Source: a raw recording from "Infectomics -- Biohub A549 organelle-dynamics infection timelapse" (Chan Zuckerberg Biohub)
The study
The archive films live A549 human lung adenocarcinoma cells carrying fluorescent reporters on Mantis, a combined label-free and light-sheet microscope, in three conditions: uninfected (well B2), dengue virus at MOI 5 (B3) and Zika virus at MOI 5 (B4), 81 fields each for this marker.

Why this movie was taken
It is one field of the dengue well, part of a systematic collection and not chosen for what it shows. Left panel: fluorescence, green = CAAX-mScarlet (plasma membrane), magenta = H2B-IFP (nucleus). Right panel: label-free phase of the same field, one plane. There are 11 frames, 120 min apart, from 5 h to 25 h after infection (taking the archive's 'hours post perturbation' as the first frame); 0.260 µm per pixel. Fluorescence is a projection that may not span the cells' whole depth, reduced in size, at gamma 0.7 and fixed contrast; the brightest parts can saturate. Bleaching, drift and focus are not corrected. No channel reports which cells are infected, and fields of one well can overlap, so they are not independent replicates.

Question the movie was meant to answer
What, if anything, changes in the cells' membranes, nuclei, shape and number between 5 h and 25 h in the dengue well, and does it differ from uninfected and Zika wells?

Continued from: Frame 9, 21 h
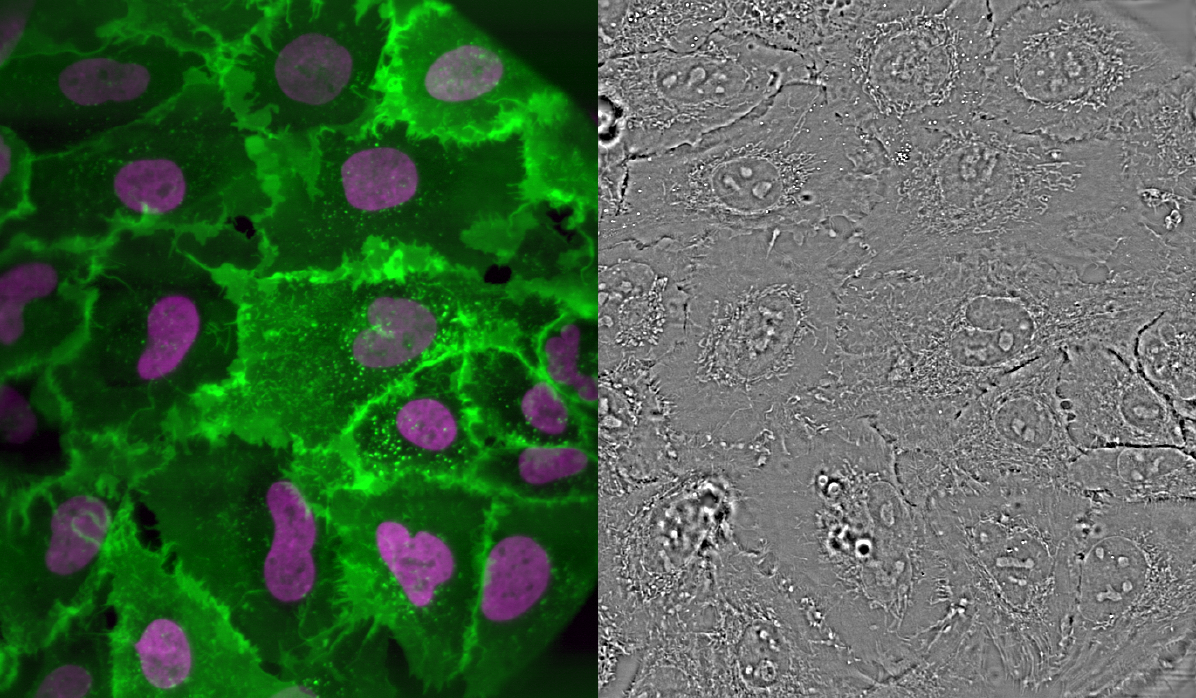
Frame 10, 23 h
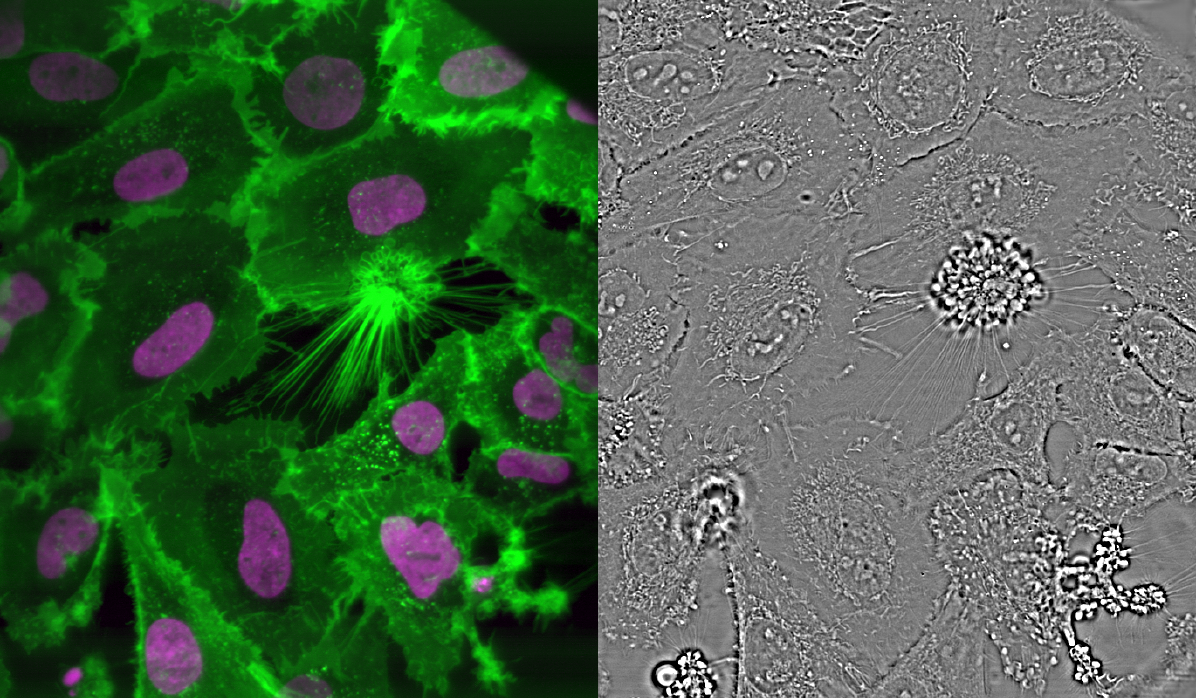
Cell death has become conspicuous: three attached cells collapse within two hours. The large punctate cell has pulled into a mulberry-like, blebbed body hanging on long CAAX-labelled retraction fibres that trace its former footprint. Mitotic rounding could leave such fibres, but the coarse blebbing and lack of visible chromosomes favour death; its H2B may lie above the projection. The lower-right cell with the smooth oval nucleus has become branching strings of blebs beside a small H2B fragment, and a bottom-left nucleus has shrunk to a bright speck by a refractile body. Both fit apoptosis, with caspase-driven actomyosin contraction, blebbing and chromatin condensation.

Most neighbours stay spread with uncondensed nuclei, and some extend lamellae toward the vacated space. But the cell with the heart-shaped nucleus, next to the blebbed strings, has turned coarsely granular in phase, perhaps from stress. The elongated cell has flattened and lost its spheres, so those were not signs of its death. The large cell's notched nucleus gave no warning either, since it had been indented since 5 h.

The timing is compatible with dengue, but phototoxicity or chance clustering remains possible without the uninfected well.

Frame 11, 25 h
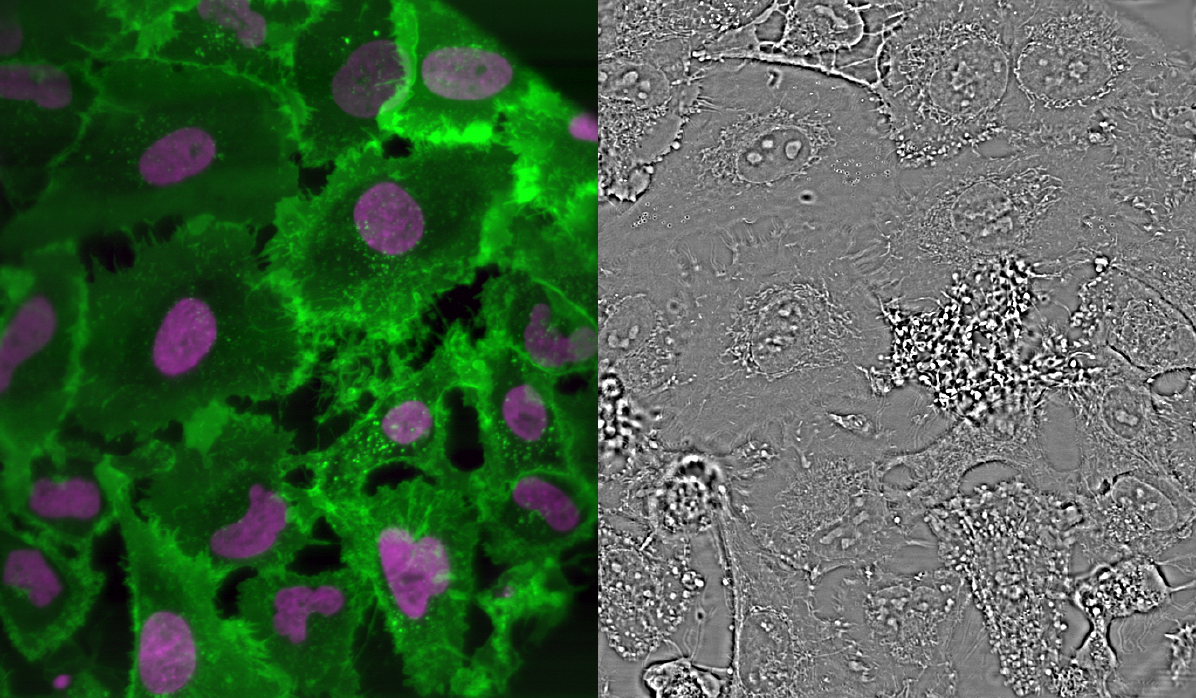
The dying cells are breaking down and their neighbours are moving in. The mulberry-like body has spread into a granular patch of tangled, CAAX-labelled tubules and blebs, and its straight retraction fibres are gone. No daughter nuclei appear there, so death now looks much likelier than mitosis. The cell above has extended its lower margin toward this debris, but a gap remains; any engulfment is a guess.

The lower-right strings of blebs have become smoother, bag-like bodies, and the bottom-left body has flattened beside a persistent H2B speck. This fits secondary necrosis, in which uncleared apoptotic cells swell and leak. At the left edge, where a dim cell had grown granular by 23 h, coarse refractile blebs now lie without a visible nucleus, probably a further death.

Survivors in the lower half have concave margins with gaps between them, suggesting contraction. The cell with the heart-shaped nucleus remains coarsely granular and a lower-left cell now looks similar, perhaps from stress, while a bent nucleus and a newly visible lobed one remain uncondensed.

By 25 h, then, death has been patchy, with single cells lost by 11 and 15 h and a cluster after 21 h, within a mostly attached, motile sheet. Linking it to dengue requires death rates across the uninfected and Zika wells.

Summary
These A549 cells form a thin, motile sheet in which protrusion and weak contacts compete with retraction. From 5 to 11 h, CAAX-labelled lamellae advanced over open substrate and overlapped. From 13 to 21 h, gaps repeatedly opened, stayed bridged by membrane fibres and resealed as neighbours moved. Most nuclei stayed uncondensed while changing shape, and nucleoli remained visible in phase. Two narrow cells at 7 h, a round cell at 11 h and rounded cells at the right edge at 15 h probably reflect division, although no frame caught chromosomes in mitosis.

Death came one cell at a time, then in a cluster. Refractile remains were present from 5 h. An upper-left cell with a fading nucleus collapsed between 9 and 11 h, and its neighbour with the knobbly nucleus between 13 and 15 h. Between 21 and 23 h, three more collapsed: the large punctate cell became a blebbed body on retraction fibres, another became strings of blebs beside an H2B fragment, and a third nucleus shrank to a speck. A left-edge cell probably followed by 25 h, as remains spread or swelled and lower survivors had concave margins. The movie supports patchy death that increases late, but not its trigger.

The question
This movie answers the question partly. Membranes and shapes change through spreading and reversible contact loss, punctuated by single collapses (5–21 h), then through clustered blebbing, collapse and local contraction (23–25 h). I count roughly 18 visible nuclei at 5 h and 20 at 25 h, including partial edge nuclei, so there is no clear net loss, but migration and division prevent a survival estimate.

The wells can be compared only loosely. Two other fields of the dengue well also show blebbed collapses, conspicuous from 17 h. Of two uninfected fields, one shows no obvious collapse and the other a few refractile bodies; one Zika field shows one or two. Automated counts of larger nuclei rose from 18 to 30 and 12 to 19 in the uninfected fields, but only from 15 to 18, 16 to 18 and 19 to 21 in the dengue fields and 17 to 20 in the Zika field. Condensed mitotic chromosomes were visible in the uninfected fields. This suggests more death and less net gain in the dengue well, and makes imaging stress alone less likely, but the scoring was unblinded, touching nuclei can merge in the counts, fields may overlap, each condition is one well, and infection is unmarked.

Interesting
1. The large punctate cell's nucleus was indented at 5 h and in most frames until it collapsed, often beside CAAX-rich membrane. It was therefore not an early warning of death. A persistent vacuole or organelle may press on it (high confidence in the indentation, low in the cause). Test with 3D lamin, endosome and ER imaging.

2. Deaths looked different: the large cell left a tubulated patch without visible H2B, those at 11 and 15 h left only faint H2B, and two others left compact H2B. They could be different death pathways, or chromatin outside the projection (low confidence). Test with full-depth imaging, caspase-3/7 and membrane-permeability reporters, and caspase inhibition.

3. At 25 h several lower survivors have bent or lobed nuclei, and the heart-shaped one lies in a cell that has been coarsely granular since 23 h. In other work, ER signal rose as dengue infection proceeded (PMC9640912), and swollen ER might press on nuclei; tension after neighbour loss is equally plausible, and the heart-shaped nucleus was lobed well before its cell turned granular (low confidence). Score nuclei blind across wells, then stain NS3, dsRNA and ER.

